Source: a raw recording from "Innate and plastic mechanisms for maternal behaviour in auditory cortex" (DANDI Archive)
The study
The authors image calcium in excitatory or inhibitory neurons of the auditory cortex of female mice while playing tones, pup distress calls and calls morphed in tempo. They ask how much of the cortex's sensitivity to pup calls is innate, and how pup experience and oxytocin shape it. Virgins were co-housed with a mother and litter, tested for pup retrieval every 12 hours and imaged at several stages.

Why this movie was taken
It samples inhibitory neurons of a C57BL/6 virgin 24 h after she first retrieved pups. Morphed calls with changed intervals between syllables were played; the session name suggests they derive from prototypical call 71b, but this is not certain. Sound times are not stored. In vivo two-photon imaging, one grey panel; a cell brightens as calcium rises with firing. The indicator is not recorded. About 3.9 frames per s; the clip is 58.6 s from the middle of a longer recording (raw frames 941-1174 of 2020). A 5-frame running mean (1.3 s) and slight spatial smoothing blur brief events; fine flicker is photon noise. Contrast is fixed; motion and bleaching are uncorrected. Scale unknown; orientation may be rotated or mirrored.

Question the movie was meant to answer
Do inhibitory neurons change in brightness while morphed pup calls are played, and if so which cells, when and for how long?

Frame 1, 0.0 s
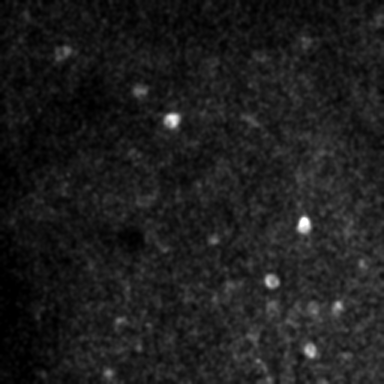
Inhibitory interneurons of the auditory cortex are the labelled cells here, and they stand apart from one another as expected of a class that makes up roughly a fifth or less of cortical neurons. The unlabelled excitatory cells lie in the dim tissue between them. In auditory cortex generally, sound reaches interneurons through thalamic and local excitatory inputs; their GABA release then limits how strongly and how long pyramidal cells fire, sharpening responses to syllable timing. Spikes open voltage-gated calcium channels, and the indicator reports the resulting calcium rise, which outlasts the spikes. By changing the gaps between pup-call syllables, the experiment asks whether these cells follow call tempo in a virgin who began retrieving a day ago, when experience and oxytocin may have altered inhibition.

At this moment a few somata dominate: two are very bright, two or three intermediate, and others barely exceed the neuropil. One intermediate cell has a slightly darker centre, consistent with indicator kept out of the nucleus, which suggests a healthy cell. The brightest could be firing, but high indicator expression, better focus or a filled nucleus would look the same. One frame therefore gives a starting level for each cell, not evidence of a sound response.

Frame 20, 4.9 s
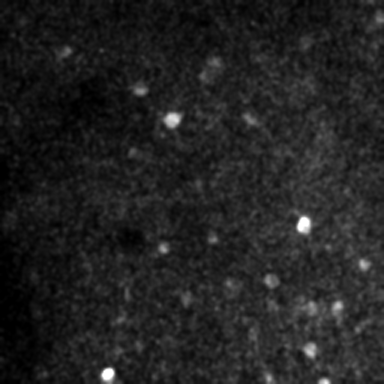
Different interneurons fire at different times rather than as one group. A cell near the edge of the field, beyond the brightest soma, begins to brighten by about 1.5 s, reaches about four times its starting signal near 3.1 s, then loses more than half of it by 4.9 s, as expected when a burst of spikes lets calcium in and pumps and buffers clear it more slowly. A second, distant soma stays dim until about 3.6 s, then climbs roughly fivefold and is among the brightest at 4.9 s, as its rise levels off. It keeps its place and outline while brightening, which favours real calcium entry. A third, beside the dark patch (probably a vessel), more than doubles its signal and stays up.

Meanwhile the ring-like cell loses about half its signal after 1.5 s, probably as calcium from earlier firing clears; its first level was therefore probably not a resting baseline. Because somata change in opposite directions while holding position, a common focus shift is unlikely. From about 3.6 s the diffuse neuropil also gains, by nearly a fifth at 4.9 s, so a weak shared input may accompany the single-cell bursts. The staggered onsets could reflect different syllable or interval preferences, or spontaneous firing; without sound times, neither can be assigned.

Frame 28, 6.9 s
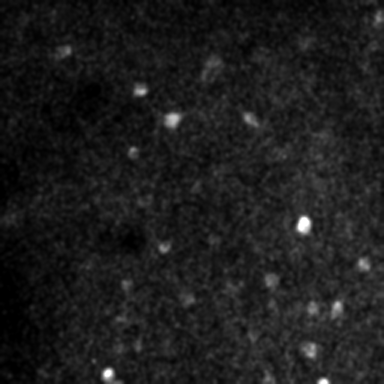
The interneuron that climbed fivefold peaks at about 5.1 s and then loses calcium: its soma is about a third dimmer by 6.9 s but still far above its early level, as expected if its burst ended and pumps are clearing the calcium. Its place and outline stay the same, so this is a convincing calcium transient. A soma cut by the lower margin, below the brightest cell, more than doubles between about 4.1 and 6.1 s and stays high, a second candidate burst.

The interneuron near the edge, beyond the brightest soma, fades to about 6.1 s and then begins to recover, possibly a second burst. A neighbour below it is brightest at about 5.6-6.1 s, then fades slightly. Two small somata beside the second bright soma gain signal gradually as that soma loses some, and the brightest soma stays high, though near-saturated display could hide changes in it.

The neuropil falls back from its small rise at 4.9 s, as if shared input had ended. The soma beside the dark patch becomes a lower crescent and fine processes come and go, so slight movement in depth may add to the smaller changes. The cells otherwise hold position, and no change can be tied to a call.

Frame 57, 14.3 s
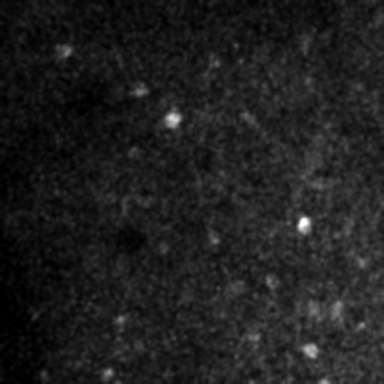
The large burst in the distant interneuron is cleared over these seven seconds, while a few other interneurons give brief further rises. The distant soma falls to near its early level by about 13.5 s with a time constant near 4 s and an unchanged outline, so calcium clearance, perhaps with tapering firing, explains it well. The edge soma beyond the brightest cell more than doubles from its 6.1 s low to a second peak near 7.6 s, then fades to near neuropil by 14 s, so this cell probably fires more than once. The cell beside the dark patch dims more gradually.

At about 11.7 s three somata brighten together and then fade: the neighbour below the edge cell and the soma at the lower margin nearly double, and the brightest soma regains about a quarter. The neuropil barely changes. Shared excitation of these cells could do this, but the field shifts sideways slightly at about 10-11 s and thin processes emerge elsewhere, so a passing change in depth could too. Otherwise the brightest soma dims by about a third, whereas the second bright soma ends near where it began. No change can be assigned to a call.

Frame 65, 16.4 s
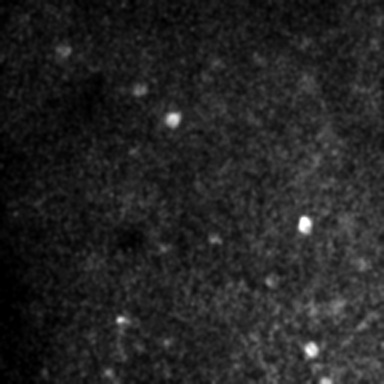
The fine processes of the inhibitory network gain signal across the field, and several somata brighten with them. The neuropil stands about a quarter above its 12.5 s level by 16.4 s, most strongly around the brightest and lower somata. The soma near the lower margin, below the brightest cell, gains about three quarters and rounds up, and the brightest soma gains about a third. A small soma below the dark patch more than doubles from about 14.8 to 16.1 s, with a faint process extending from it. Common excitatory input, from thalamus or local pyramidal cells, could raise calcium in somata and thin dendrites together; in visual cortex, neuropil responds to stimuli more reliably than nearby somata do (PMC5519560).

A changed depth could contribute. From about 15.1 s a long oblique neurite comes into view beside the lower soma, while the distant elongated body fades out, and calcium alone would not readily swap structures. Yet the field holds its sideways position, and the outlines in view overall change no more than at quieter times. The soma farthest from the brightest cell dims gradually, so not every interneuron joins. No call can be assigned.

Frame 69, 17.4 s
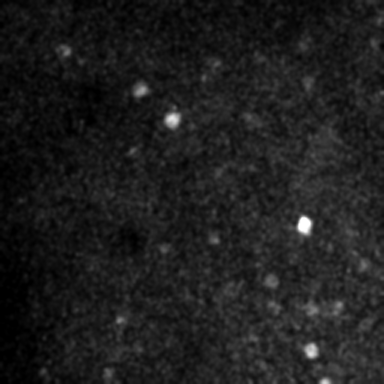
The shared gain of a second ago subsides in the finest processes first. The neuropil loses most of its rise by 17.4 s, and the small soma below the dark patch falls to less than half its 16.1 s peak as its process fades, which is quick but possible for a brief burst whose calcium is cleared. The lower soma begins to fall as well. Calcium normally clears faster from thin dendrites than from somata, so ending input would give this order. The oblique neurite beside the lower soma shrinks to a short, faint remnant at the same time, so movement back to an earlier depth could also be part of it.

Other somata still gain over the same second. The brightest soma climbs further into saturation, and the close neighbour of the second bright soma, across the field, nearly doubles, growing larger and brighter through 17.4 s. The dim cell between the brightest soma and the lower margin fills from a partial patch into a round body by 16.9 s, with little gain in total signal, which fits a change of section. The neighbour could be firing late, but its change in size also fits refocusing.

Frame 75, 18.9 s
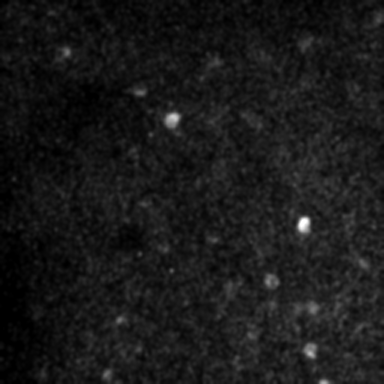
The shared gain that peaked near 16 s ends in the somata as well. The neuropil falls to its lowest level so far by 18.9 s. The lower soma loses about a third more of its signal and the brightest soma about a quarter, and the close neighbour of the second bright soma loses more than half. A common input that stopped, followed by calcium clearance over a second or two, would give this pattern, with the somata trailing the thin processes.

Movement in depth probably adds to it. The neighbour flattens from a round body to a sliver with a short process, which clearance alone would not readily produce, so its earlier gain is weak evidence of firing. The cell between the brightest soma and the lower margin keeps its signal but turns from a filled disc into a ring by about 18.2 s, as if the plane now crosses its nucleus, from which the indicator seems largely excluded. One small body near the lower soma fades into the neuropil. No soma shows a convincing new burst.

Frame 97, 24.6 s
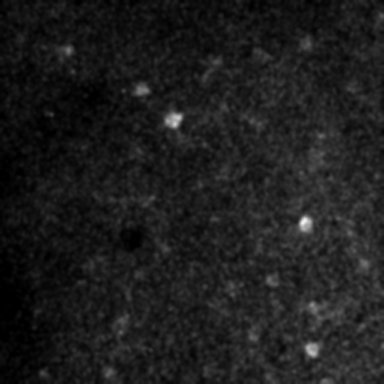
Shared activity stays low for most of this interval, with one candidate calcium fall at its start. The brightest interneuron drops to about half its 17-18 s level by 20.0 s and stays near there with its body still in view. A bout of firing ending could do this, but a small tilt or shift off the cell's centre would look similar.

The cortex shifts slightly sideways near 21 s, and probably in depth too. The dark patch, probably a vessel, becomes a sharper, rounder hole by 24.6 s; it has no labelled cell to change its calcium, though dilation could also alter it. The neighbour of the second bright soma fills from a sliver back to a rounded body, most clearly after 21.8 s, and the ring-shaped cell loses its dark centre and fades. A faint soma near the lower cells appears around 22.8-23.6 s, then blurs into haze. The lower soma slowly regains about a third of its signal.

Only at the end, from about 24.2 s, do the neuropil, the brightest soma and the neighbour across the field begin to gain together, so a shared rise may be starting.

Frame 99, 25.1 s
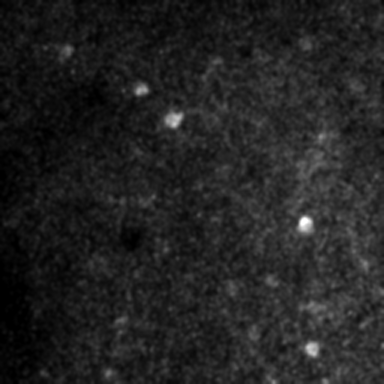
The fine processes of labelled interneurons gain signal together across the field, most strongly in a diffuse band running from the brightest soma toward a small bright spot farther off. The neuropil climbs about another tenth from 24.6 to 25.1 s, continuing a rise that began near 24.2 s. Somata join: the brightest becomes brighter and fuller, and the neighbour of the second bright soma strengthens and becomes more compact. Common excitatory input, thalamic or local, could raise calcium in many thin dendrites and in these cells at once. The last comparable rise peaked some nine seconds earlier, near 16 s, so the input may recur, as repeated sounds would make it do; spontaneous activity or a change in arousal could too. The frame averaging makes the true onset uncertain.

Tissue movement remains an alternative. The dark patch loses its crisp outline again, and a faint elongated body far from the lower cells dissolves, so the depth may be changing. But the bright cells barely move sideways, and a change of depth alone would not readily brighten nearly the whole labelled neuropil. The second bright soma and the lower soma change little, so the rise is not uniform, and it cannot be tied to a call.

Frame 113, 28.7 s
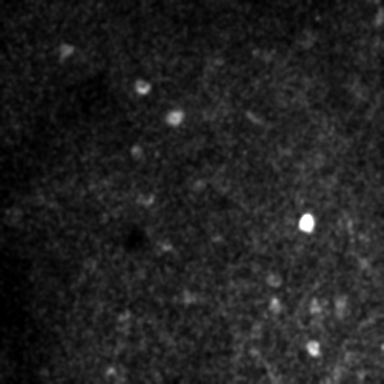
The shared gain in the neuropil peaks near 25.6 s, more than a third above its level two seconds earlier, and stays high to about 28 s before it eases. The brightest interneuron gains with it and keeps climbing until its whole body saturates the display by 28.7 s. Sustained shared input could do this, although refocusing may account for part of the brightest cell's recovery.

The brain also moves: the somata and the dark patch shift together, by a small fraction of a soma's width, peaking near 27.3 s. Because the neuropil begins to rise about two seconds earlier, this displacement does not readily explain the rise's start. It probably does bring a change of depth. Several faint somata emerge almost together by 27.4-28.2 s: a group above the lower soma, others between the second bright soma and the dark patch, and a short oblique process. The neighbour of the second bright soma opens from a filled disc into a crescent, and the cell between the brightest soma and the lower margin is a ring again, as if the plane now crosses their nuclei.

The neuropil band resolves into fine threads at 25.6 s, then fades into a more even haze by about 27.4 s.

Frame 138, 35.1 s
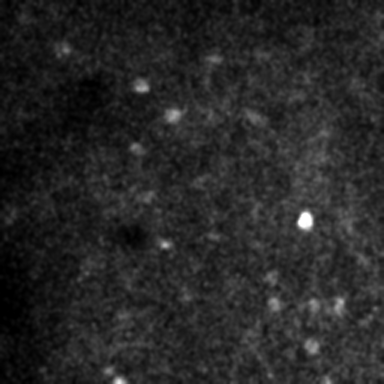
A new shared gain in the neuropil begins near 34.2 s and is already about a third up by 35.1 s, while the whole field shifts by roughly a sixth of a soma's width. Input to many fine processes and a bodily movement may be arriving together; in other mice, sounds can trigger small whole-body twitches that accompany changes in arousal (PMC13326863). The simultaneous change of depth makes the calcium part uncertain.

Earlier, the lower interneuron brightens briefly to about 30.3 s, loses over a third of its signal by 31.7 s and then declines further to a low level near 34-35 s, as if firing tapered and calcium was cleared. The brightest interneuron dips at about the same time, becoming smaller and uneven at 31.7 s, but fills the display again by 33.0-34.0 s. Because only one recovers, a shared passing dip in depth cannot explain both fully, but the lower soma also becomes rounder and more evenly dim, so a lasting shift off its brightest part remains possible.

The somata between these two fade through 31.7-33.0 s and partly return by 35.1 s; the short oblique process across the field strengthens at 33.0-34.0 s, then blurs. The soma appearing at the lower margin gains from about 30 s, before the field shifts, so sideways drift explains only its last step.

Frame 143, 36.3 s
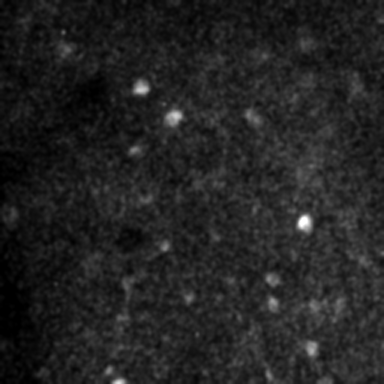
The shared rise in the neuropil peaks at about 35.4 s, when it stands more than a third above its 33.9 s level across nearly the whole field, and then falls by about a sixth by 36.3 s. Input to many thin dendrites ending would do this. The displaced somata and dark patch move most of the way back over the same second, however, so brain movement accompanies the rise and fall and part of the change may be re-sectioning. The peak comes about ten seconds after the one near 25.6 s, which keeps recurring drive, from sounds or arousal, a possibility.

Somata do not simply follow. The second bright soma and its neighbour become brighter and fuller through 36.3 s, while the brightest soma's saturated core shrinks. As two somata beyond the lower group blur into the neuropil, a neighbour nearer the brightest cell becomes compact and distinct, and by 36.1-36.3 s a thin process emerges below the dark patch. An oblique neurite near the lower margin comes into view from 35.3 s and is shortened again by 36.3 s. These changes of outline favour a changed depth over a general change in inhibitory firing.

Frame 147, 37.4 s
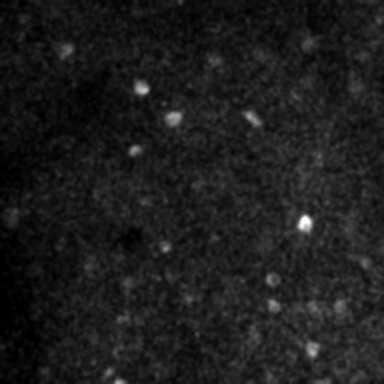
The cortex is probably settling at a depth that cuts several interneurons more cleanly, rather than these cells firing together. The short oblique structure between the brightest soma and the bright pair across the field sharpens steadily from a broad, faint blur into a crisp rod by 37.1-37.4 s. Calcium entry could brighten it, but narrowing while brightening fits refocusing better. I called it a process, but its thickness also allows a small elongated soma or a thick dendrite near its cell body.

Meanwhile the cell between the brightest soma and the lower soma becomes a clear ring, as the plane crosses its indicator-poor nucleus, and the thread-like process below the dark patch fades. The neuropil haze beside the brightest soma keeps weakening; less input to fine dendrites could contribute, but the simultaneous changes in outline favour depth. The brightest interneuron remains saturated and the lower soma largely holds its signal, so no cell shows a convincing new burst.

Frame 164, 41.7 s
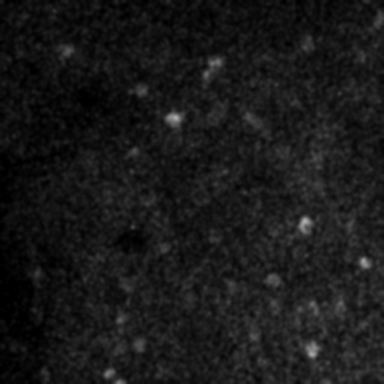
The small interneuron at the edge, beyond the brightest soma, gives one of the clearest bursts: it climbs about fourfold from near neuropil at 37.4 s to a compact, bright body by 38.7-39.0 s, then falls by some two fifths by 40.3 s and more by 41.7 s. A fast rise and slower fall fit spikes admitting calcium that is then cleared, and it begins while the brightest cell is still saturated and the neuropil is quiet. It is probably the cell that did this near 3.1 and 7.6 s, so it may fire repeatedly, though refocusing is not excluded and no call can be assigned.

From about 38.5 s several other interneurons lose more than half their signal: the brightest soma, one of the bright pair across the field, the soma above the lower one and the oblique rod. Less firing in these cells could contribute, but their outlines change too. The brightest soma shows a darker centre by 41.0 s, as if the plane now crosses its nucleus, the ring cell below it fills in, and two small adjoining bodies emerge beyond the rod while the other of the bright pair persists. A change of depth is therefore the more likely cause.

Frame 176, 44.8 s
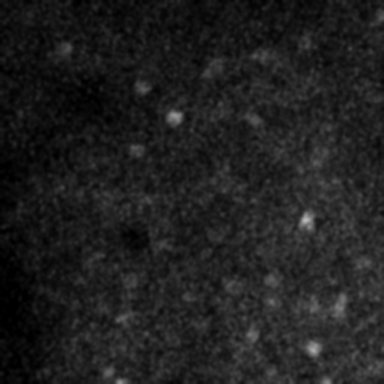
A third strong shared gain in the neuropil begins here: from its lowest level of the clip near 42 s it climbs by about a third by 44.8 s, across the field. The rise starts near 43 s, while the cells still hold position; the somata and dark patch begin to shift together only after about 44.2 s. Input to fine dendrites may therefore come first and a movement follow, although a change of depth before the visible shift cannot be excluded.

The edge interneuron beyond the brightest soma loses most of its remaining signal by about 42.1 s and is a faint patch by 43.8 s. This last step is faster than its earlier decline, and the soma stretches and blurs, so it probably leaves the imaging plane as its calcium clears. That affects the tail of its burst more than the rise near 38-39 s.

Other somata are cut at new depths. The brightest cell loses its darker centre after about 42.2 s, while the lower soma briefly becomes a ring near 42.7-43.3 s and then fills again. By 44.8 s the adjoining pair fades into haze while the second bright soma's neighbour, a soma above the dark patch and an elongated body above the lower soma emerge together.

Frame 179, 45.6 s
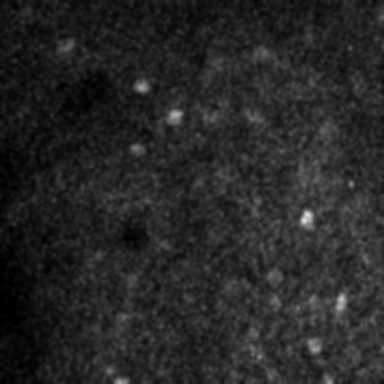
The shared gain continues and is now among the largest of the clip: by 45.6 s the neuropil stands more than half above its 42 s level across the field. The brain is moving at the same time, with the somata and dark patch displaced by roughly a fifth of a soma's width. Calcium in many thin dendrites responding to common input, a bodily movement or change in arousal that recruits interneurons, and a new depth with more labelled processes could each contribute. This rise comes about ten seconds after the one at 35.4 s, as a recurring drive would predict.

Individual somata change outline, so their signals are hard to read. The elongated interneuron above the lower soma gains steadily while its blurred outline tightens into a compact spindle, and the second bright soma's neighbour brightens step by step. Firing could raise calcium in both, but narrowing while brightening fits better focus, so neither is a convincing burst. The lower soma dims slightly and becomes patchier, and small bodies beside it fade into the brighter neuropil. The brightest interneuron becomes more compact and gains a little.

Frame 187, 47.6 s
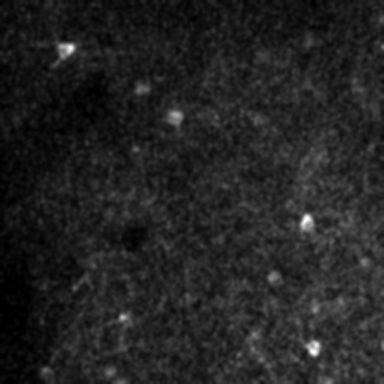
The interneuron farthest from the brightest cell gives a strong candidate burst in soma and proximal dendrite together. Its signal triples from about 46.2 to 47.4 s, as a faint round patch becomes a bright triangular body with an oblique process, which fits spikes invading the dendrite. It climbs most steeply from about 46.6 s, when the somata sit at a nearly steady displaced position, so the sideways movement itself does not track the rise. A depth that cuts its dendrite remains an alternative, because an oblique neurite and a small body with fine processes appear below the dark patch at the same time.

The lower soma more than doubles between 45.4 and 46.9 s, and the small soma below the dark patch triples and then fades; these two also rose together near 16 s. Meanwhile the shared neuropil gain peaks near 46.1 s, some 60% above its 42 s level, and falls by 47.6 s. Common input to dendrites and several somata could explain this group. Depth accounts for other changes: the spindle above the lower soma nearly vanishes between 45.8 and 46.6 s, faster than clearance would readily allow, and the second bright soma's neighbour dims. The brightest cell gains modestly.

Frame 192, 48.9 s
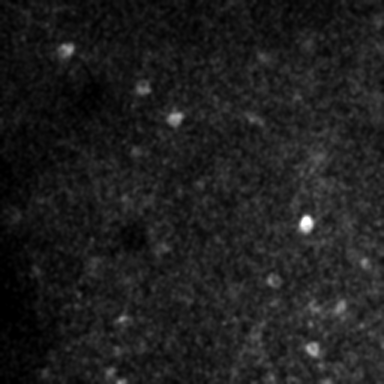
The farthest interneuron loses signal as a cell clearing calcium after a burst would: it falls by about 40% from its 47.4 s peak by 48.9 s, smoothly and from a fixed place, with the thin process fading before the soma. Clearance is expected to be faster in a dendrite than in a cell body. The neurite below the dark patch vanishes over the same time, however, so a changed depth may contribute.

The brain settles back to its earlier sideways position by 48.9 s and the neuropil keeps easing. The depth is probably close to the one cut near 37 s, because the same combination of outlines recurs: the brightest interneuron fills until its body saturates, the cell below it opens into a ring around its indicator-poor nucleus, and the oblique rod across the field tightens again. Firing in the brightest cell could add to its gain of about a third, but this repeated pairing with other cells' shapes favours depth.

The lower soma loses about a third of its signal and hollows into a ring, as if calcium is falling or the plane now crosses its nucleus. A soma between the lower and brightest cells emerges from haze after 48.1 s and sharpens as it brightens, so it is a weak candidate.

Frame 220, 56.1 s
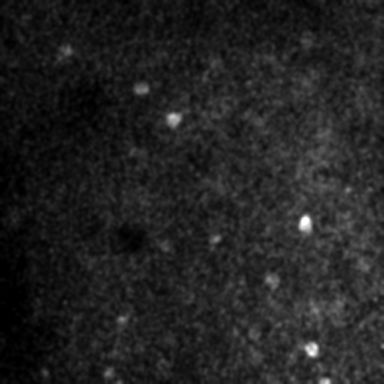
Another shared gain in the neuropil builds between 54.8 and 56.1 s, about a fifth above its earlier level, weaker than the ones near 35 and 46 s and strongest around the brightest soma. Somata gain with it: the brightest rises by more than half and saturates again, the lower soma and one at the lower margin brighten by about half, and the second bright soma's neighbour strengthens into a short bar. Common excitatory input could raise calcium in these cells and their fine dendrites. The rise comes about ten seconds after the last, and this time the field hardly shifts sideways, so movement explains it less readily. A changed depth still may contribute, since a small body appears beyond the dark patch.

Earlier, the farthest interneuron completes its decline, returning near its former level by about 52-53 s, as expected for calcium clearance after its burst. The brightest cell falls to less than half by 51.2 s, when the oblique rod is also almost lost; it partly recovers, then shrinks again at 54.8 s. The lower soma instead recovers its ring by 52.5 s and gains slightly, which argues against a common firing pause and favours re-sectioning of the brightest cell.

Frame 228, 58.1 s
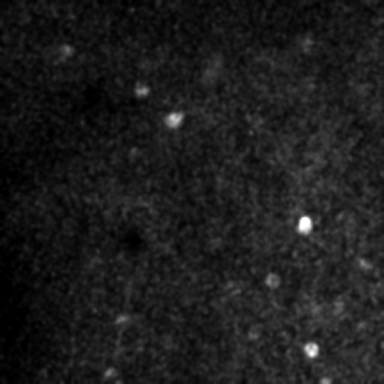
The shared gain is transient: the neuropil peaks near 56.1-56.3 s and is back to its earlier level by 58.1 s. The somata follow a little later. The lower soma peaks at about 56.8 s and then loses about a quarter, the second bright soma's neighbour also peaks near 56.8 s, and the brightest soma fills out by 56.8-57.1 s and stays saturated before easing. The soma at the lower margin falls earlier, with the neuropil. A brief common input, with calcium clearing faster from thin processes than from most somata, would give this order. It resembles the earlier shared rises, which peaked roughly nine to twelve seconds apart.

Some change of depth is also likely. The cell between the brightest and lower somata opens into a ring around its indicator-poor nucleus by 57.9 s, the small body beyond the dark patch fades away, and a fine process emerges beside a soma below that patch. The second bright soma also broadens obliquely.

As the clip ends, a few interneurons stand out with individual bursts and the neuropil with repeated shared rises, but none can be linked to a morphed call without sound times.

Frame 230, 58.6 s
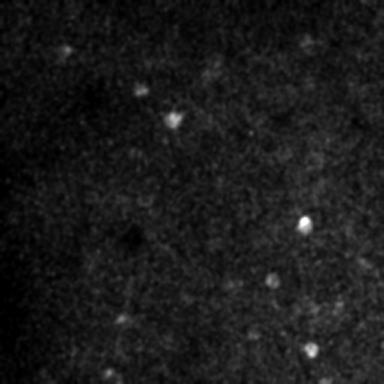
The labelled interneurons show no new burst in the last half second; several lose a little signal as the cortex probably drifts again. The brightest soma dims on the side nearer the ring cell, so its saturated core shrinks step by step, and the small soma at the edge beyond it fades to a faint oblique streak. Calcium clearance after firing could lower both, but an uneven loss within one soma fits a tilted or shifted section better.

The fine process beside the soma below the dark patch also nearly disappears, while the second bright soma and the lower soma largely keep their signal, the latter with a less distinct dark centre. The neuropil haze weakens further, which could mean less input to thin dendrites. The late one-sided gain therefore did not develop into sustained inhibitory activity, and a call response remains undetermined without sound times.

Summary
Sparse inhibitory interneurons in auditory cortex carry an indicator that brightens when spikes admit calcium and dims as it is cleared. In other work, their GABA release limits pyramidal firing and sharpens sound timing. Here a few cells burst individually. A distant soma rises about fivefold from 3.6 to 5.1 s and decays to near its early level by 13.5 s with an unchanged outline. An edge interneuron peaks near 3.1, 7.6 and 38.8 s. The farthest interneuron triples at 46.2-47.4 s and decays by about 53 s.

The neuropil also brightens and fades across the field six times, peaking near 4.8, 16.3, 25.7, 35.4, 46.1 and 56.3 s, by roughly a fifth to 60%. Some somata, including the brightest and the lower one, join several of these rises.

Movement of the cortex complicates this. The somata and the probable vessel are displaced together near 27.3, 34.9 and 45.6 s and return. The cell below the brightest soma alternates between ring and filled disc, as if the plane left its nucleus and came back.

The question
Yes for brightness, but the movie does not show that pup calls cause it. The best single cells are the distant soma (3.6-13.5 s), the edge interneuron (1.5-6 s, 6.6-13 s and 37.4-42 s) and the farthest interneuron (46.2-53 s). Each rises within one or two seconds and decays over several; averaging blurs onsets. The distant soma is the most secure, since its outline holds; depth change remains possible for the others. The shared neuropil rises last about two to five seconds. Three (4.8, 16.3 and 56.3 s) come with almost no sideways displacement, and two others begin before it, so lateral movement alone does not explain them. Their spacing of 9.4-11.5 s would suit repeated sounds, but six peaks are few, sound times are missing, and another morphed-call recording from this mouse shows no clear rhythm of that kind. The brightest soma often saturates the display, hiding changes. One session cannot show an effect of experience or oxytocin.

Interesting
1. Neuropil rises recur about every ten seconds. They could be shared responses to the calls; in mouse visual cortex, neuropil patches respond more reliably than nearby cells (PMC5519560). Slow fluctuations in arousal or residual depth change are alternatives. I am confident that the rises occur, and have low confidence in their cause. Aligning the full recording to sound times, with silent trials as control, would test it.

2. The cortex shifts during or just after three of the largest neuropil rises. In mice, tones can elicit small whole-body twitches and pupil dilation (PMC13326863), so a call might drive both movement and interneurons. Axial motion during running can also mimic calcium signals (PMC7318612). I am fairly sure of the movement, not its cause. Body video and a calcium-independent reference label with fast volumetric imaging would separate these.

3. The brightest interneuron is usually the brightest cell, yet its signal varies about fourfold and is lowest near 42 s. It may fire tonically with pauses, or express more indicator and move through the plane; the second is at least as likely, because its outline changes too. Targeted electrical recording, unsaturated data and post-hoc staining for interneuron subtype would separate these.

